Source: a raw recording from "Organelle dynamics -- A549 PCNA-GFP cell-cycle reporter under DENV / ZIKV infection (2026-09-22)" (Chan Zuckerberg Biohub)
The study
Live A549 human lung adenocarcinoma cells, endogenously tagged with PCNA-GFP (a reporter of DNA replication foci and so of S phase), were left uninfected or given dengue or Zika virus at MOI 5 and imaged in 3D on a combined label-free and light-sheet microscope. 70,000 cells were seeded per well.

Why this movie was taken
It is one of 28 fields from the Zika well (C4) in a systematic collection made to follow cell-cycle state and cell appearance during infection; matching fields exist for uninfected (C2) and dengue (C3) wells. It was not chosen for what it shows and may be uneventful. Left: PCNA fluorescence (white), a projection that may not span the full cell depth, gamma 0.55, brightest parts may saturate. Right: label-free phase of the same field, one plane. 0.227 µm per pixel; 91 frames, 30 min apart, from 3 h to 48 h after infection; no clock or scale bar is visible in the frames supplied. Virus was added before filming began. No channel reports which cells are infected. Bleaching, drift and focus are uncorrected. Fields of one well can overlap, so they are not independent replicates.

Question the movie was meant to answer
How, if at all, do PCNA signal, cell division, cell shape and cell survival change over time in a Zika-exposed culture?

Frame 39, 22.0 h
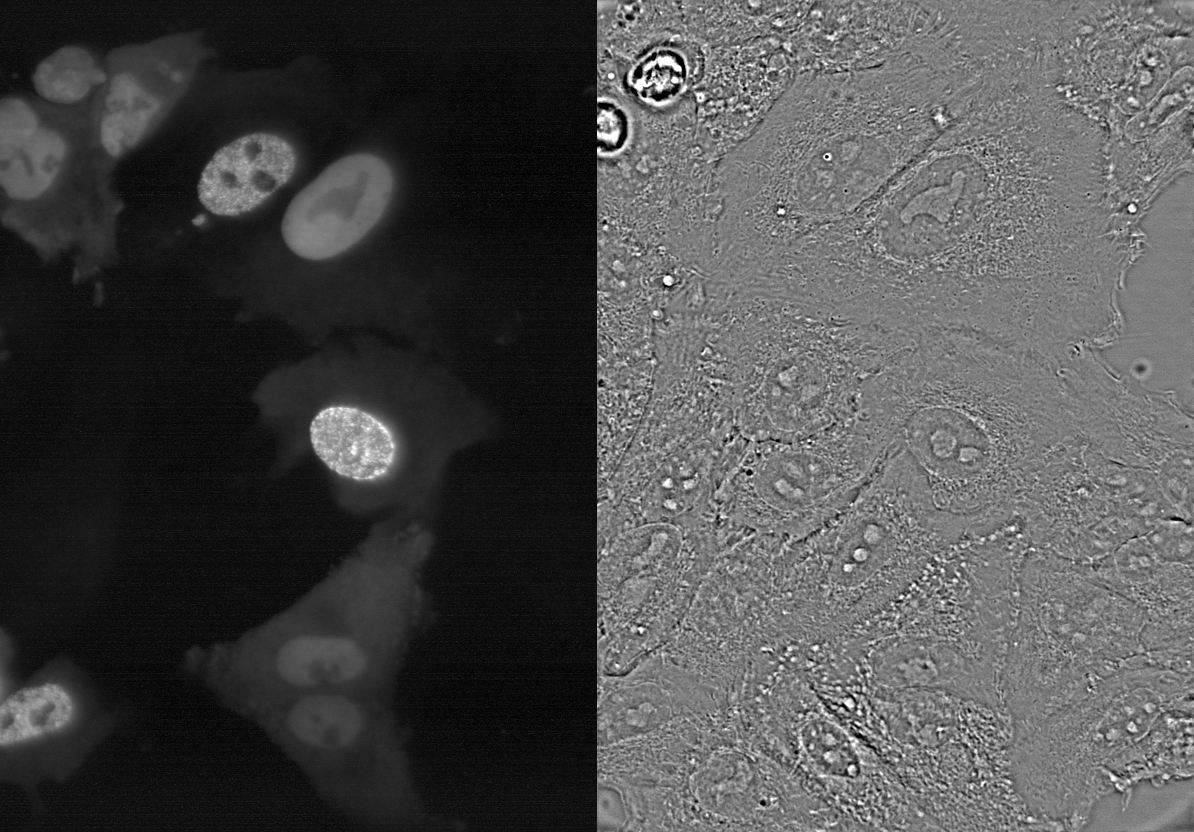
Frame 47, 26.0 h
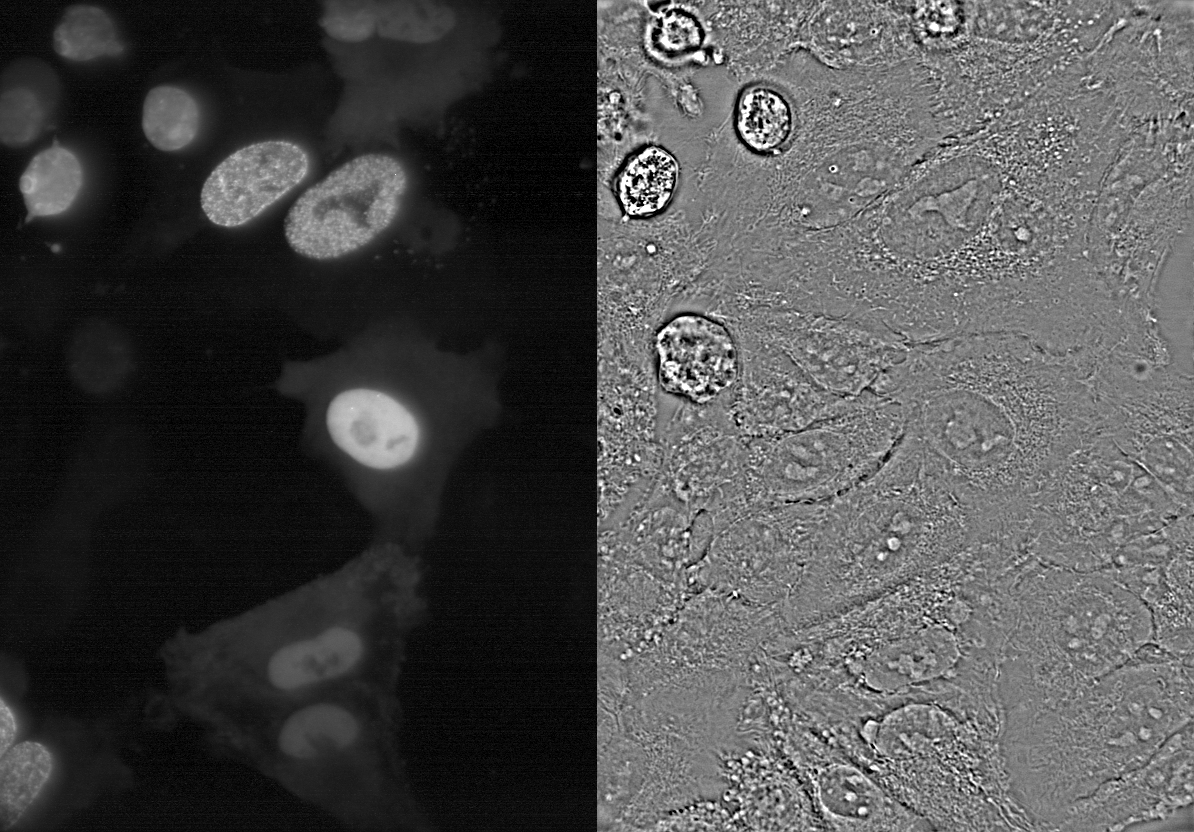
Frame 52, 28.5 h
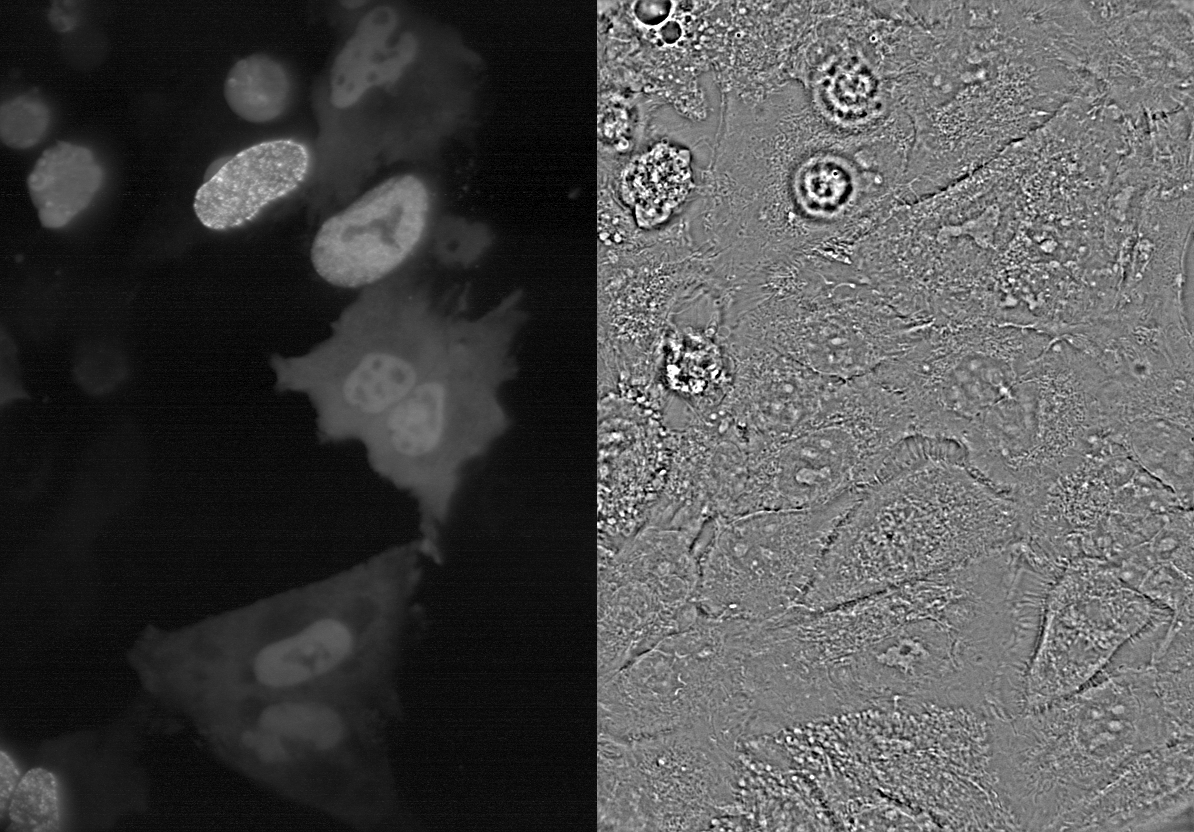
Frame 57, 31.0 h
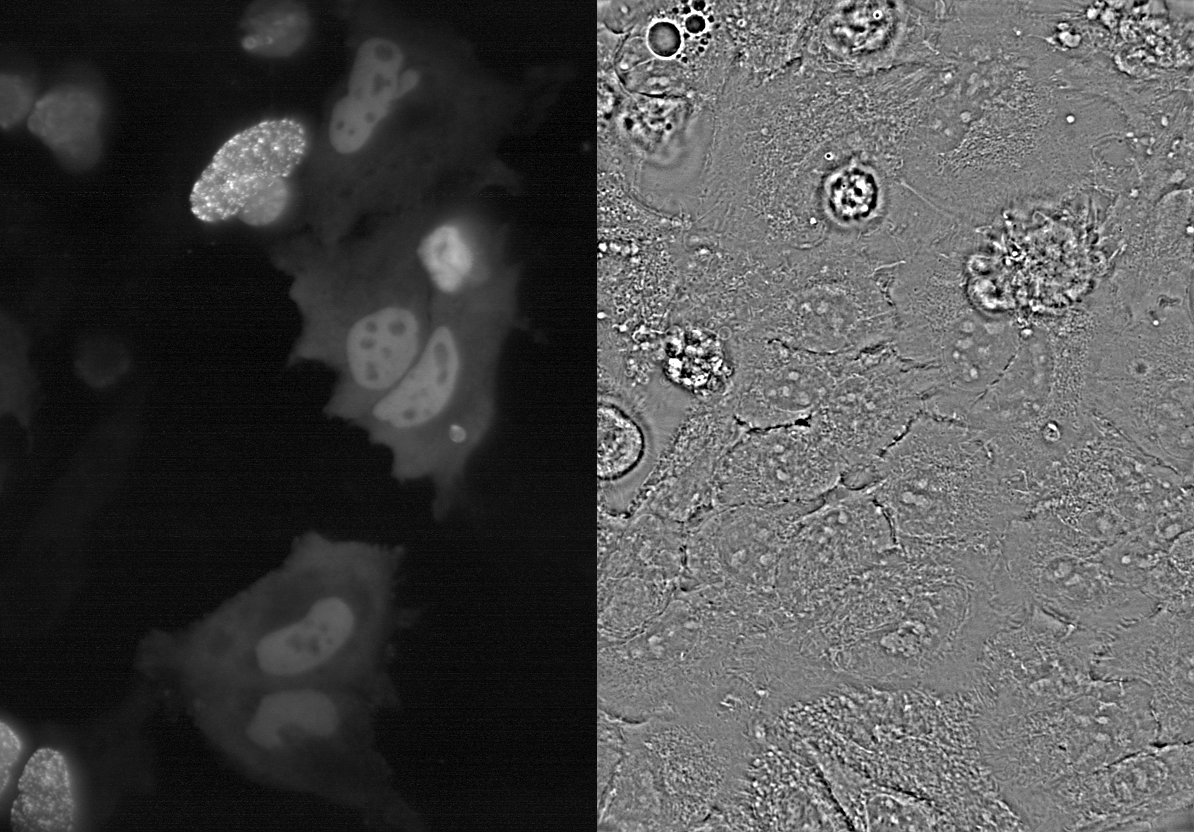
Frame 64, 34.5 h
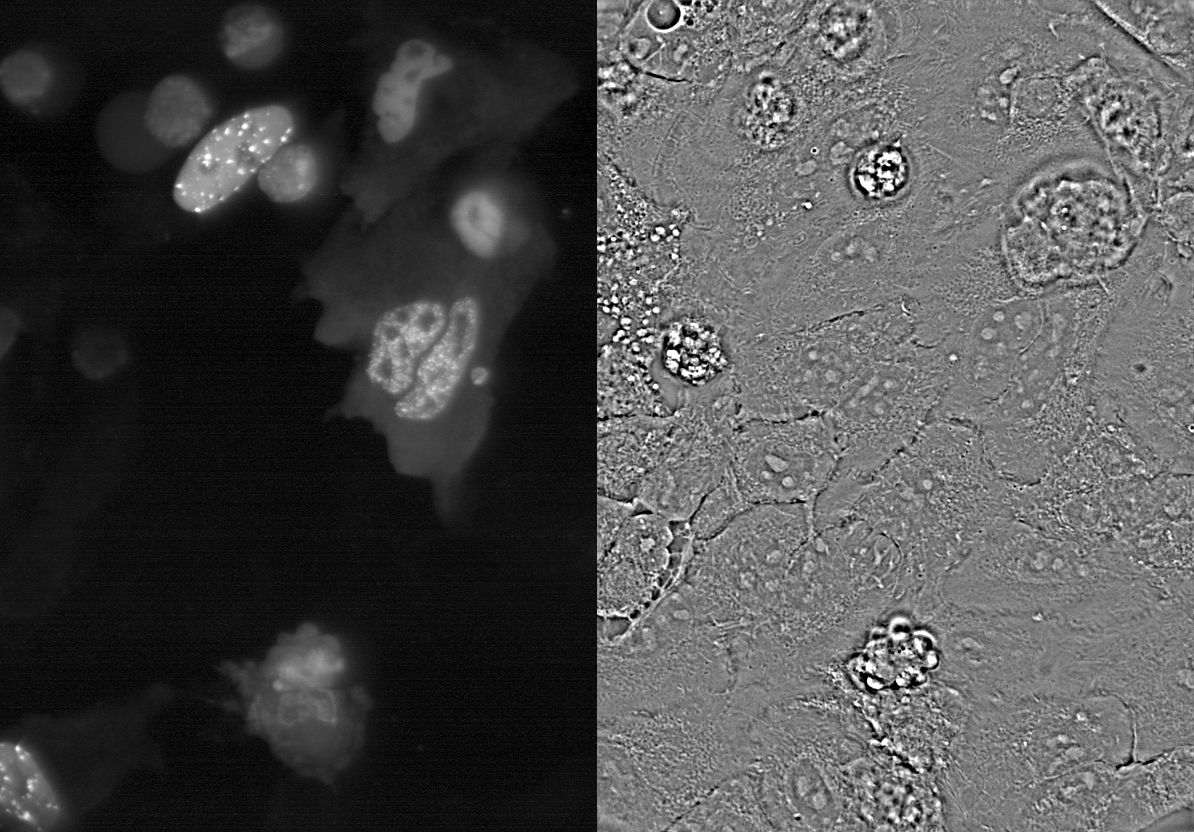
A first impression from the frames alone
Tracked deaths fall in G1 or early S; none is seen in late S or G2. Seen: the tracked PCNA-positive deaths are daughters with smooth nuclei and no visible S phase since birth, plus one cell about 6 h into S. Nuclei followed into late S or G2 went on to mitosis, some of them beside dying cells. Inference: vulnerability may depend on cell-cycle phase, or stressed infected cells may stall in G1 before dying, so that G1 marks damage rather than causing it. Time since birth and small numbers confound this.

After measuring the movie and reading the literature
Some Zika-exposed cells die in late S phase
In this movie none of eight dying cells was late in copying its DNA, but about one such death would be expected at most, and two cells in other fields of the same Zika-treated well did die at that stage.

Untested first: I did not measure late-S and G2 time in the other fields, so the reader's refutation test, deaths in proportion to time in phase, is incomplete. There is no infection marker, one Zika well, and deaths were scored by eye.

The first reader saw that dying cells in this field were in G1 or early S, never in late S or G2. In the main movie this is right for 8 of 8 deaths. Seven were daughters with smooth nuclei since birth. The eighth, a large nucleus, switched on foci at frames 41-42 and condensed at frame 54, about 6 h into S. A texture measure, 0.04 before S and 0.10-0.36 in S in an uninfected cell, agrees.

The absence carries little weight. After frame 30 only 11.8% of nucleus-time was late S or G2; no death there among eight has P = 0.37, or 0.53 with sisters grouped.

Four other Zika fields gave about 18 deaths, 6 of them in S. Two of these look late. In 0035 a cell entered S at frames 22-23, reached coarse foci at frames 60-66 and died at frame 77. In 0073 a cell showed coarse foci at frames 49-54 and was dead at frame 55; its texture was tracked only to frame 48, at 0.21, below control late-S peaks, so this case rests on the eye. Four others died about 14-20 h after S onset without a clear late pattern. S deaths (33%) match rough S occupancy (about 32%, weighted). So late S does not fully protect. But about 2 late-S deaths in 26, and no demonstrated G2 death, leave a modest shortage possible. A large smooth nucleus in 0061 that died near frame 79 could not be staged.

Two inferences remain open. Some doomed daughters stayed smooth 15-27 h, longer than several control daughters, but one control cell never entered S and two main-movie daughters entered at about 6 h. And in 3 of 7 S-phase deaths foci faded without coarsening, against 2 that coarsened and 2 unclear. A smooth nucleus at death therefore does not prove G1.

Could the display produce this? A projection that misses part of the depth, or focus loss in a rounding cell, can blur foci and make S look like G1; texture in the 0035 cell fell and returned within four frames. It cannot create the coarse foci that refute the absence. Normalising to nuclear mean limits bleaching effects.

The record has no paper. The nearest paper I opened links Zika to checkpoint failure and mitotic catastrophe in neural progenitors, not to phase at death in A549 cells. The claim of absence should be dropped.

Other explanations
1) Graded protection in late S/G2 (about 15%). For: 0 of 8 in the main movie, about 2 of 26 overall, no G2 death shown. Against: S-phase deaths match S occupancy roughly, and the main-movie absence is within chance. Absolute protection is excluded in late S by the 0035 cell.
2) Infected daughters stall in G1 before dying (about 30% as a contributor; compatible with the best explanation). For: lower sisters and top cell smooth for 15-17 h, one 0035 daughter about 27 h, against about 6-8 h from birth to S in several control daughters. Against: one control cell stayed smooth all movie, and the two central main-movie daughters entered S about 6 h after birth. No formal G1-length comparison was run.
3) Phase misread (contributes). The large nucleus looked smooth at f53 although it had entered S 6 h earlier, so smooth nuclei with no recorded birth cannot be called G1. Daughters tracked from birth are not affected.
4) Focus loss or projection mimicking foci fading (about 15% for a given cell). Against it for the large nucleus: flat, with a sharp nucleolar edge, at f52-53. For it in the 0035 lower cell: texture fell and returned between f67 and f71.

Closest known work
Nearest opened: PMC9093132 (passages). Zika in human neural progenitors causes DNA damage without activating G1/S or G2/M checkpoints, and unscheduled mitotic entry ending in mitotic catastrophe. Same: Zika, cell-cycle control linked to death. Differs: neural progenitors, staining and blots in the passages read, death tied to mitosis, no PCNA phase-at-death count. What is left as new is only an unpowered descriptive count, not a finding.
Not opened, abstracts only: PMC5133962 (p53 activation and genotoxic stress); PMC5682681 (gamma-H2AX in neural stem cells); PMC9606669 (DNA-PKcs restricts Zika in epithelial cells); PMC9640912 (live single-cell dengue reporter).
No paper found in six searches scores PCNA phase at death in Zika-exposed A549 cells.

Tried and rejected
- Automatic phase occupancy (texture above 0.085) is contaminated by apoptotic debris and merged nuclei (other2 track 25 after f70; other2 track 28 area jumps), so it is only a rough guide and deaths were scored by eye.
- Completed S lengths: control median 14.5 h (n=6), Zika 12.5 h (n=9), Mann-Whitney P=0.07. This goes against a general slowing of S in the Zika well, but is biased: cells with long S die before completing it.
- Median S onset to death in other fields 16.25 h (n=6): not comparable with completed S for the same reason.
- Large smooth nucleus in 0061 (area about 7000 px, smooth f1 to about f78, dead about f79): possible G2 or G1 death, cannot be staged without DNA content.
- A 0073 cell finished S at f49 and stayed smooth, large and lobed to f91 without dividing or dying: not a G2 death; if anything it favours survival after S.
- Two central main-movie daughters in S from f63 to the end (14.5 h) were alive.

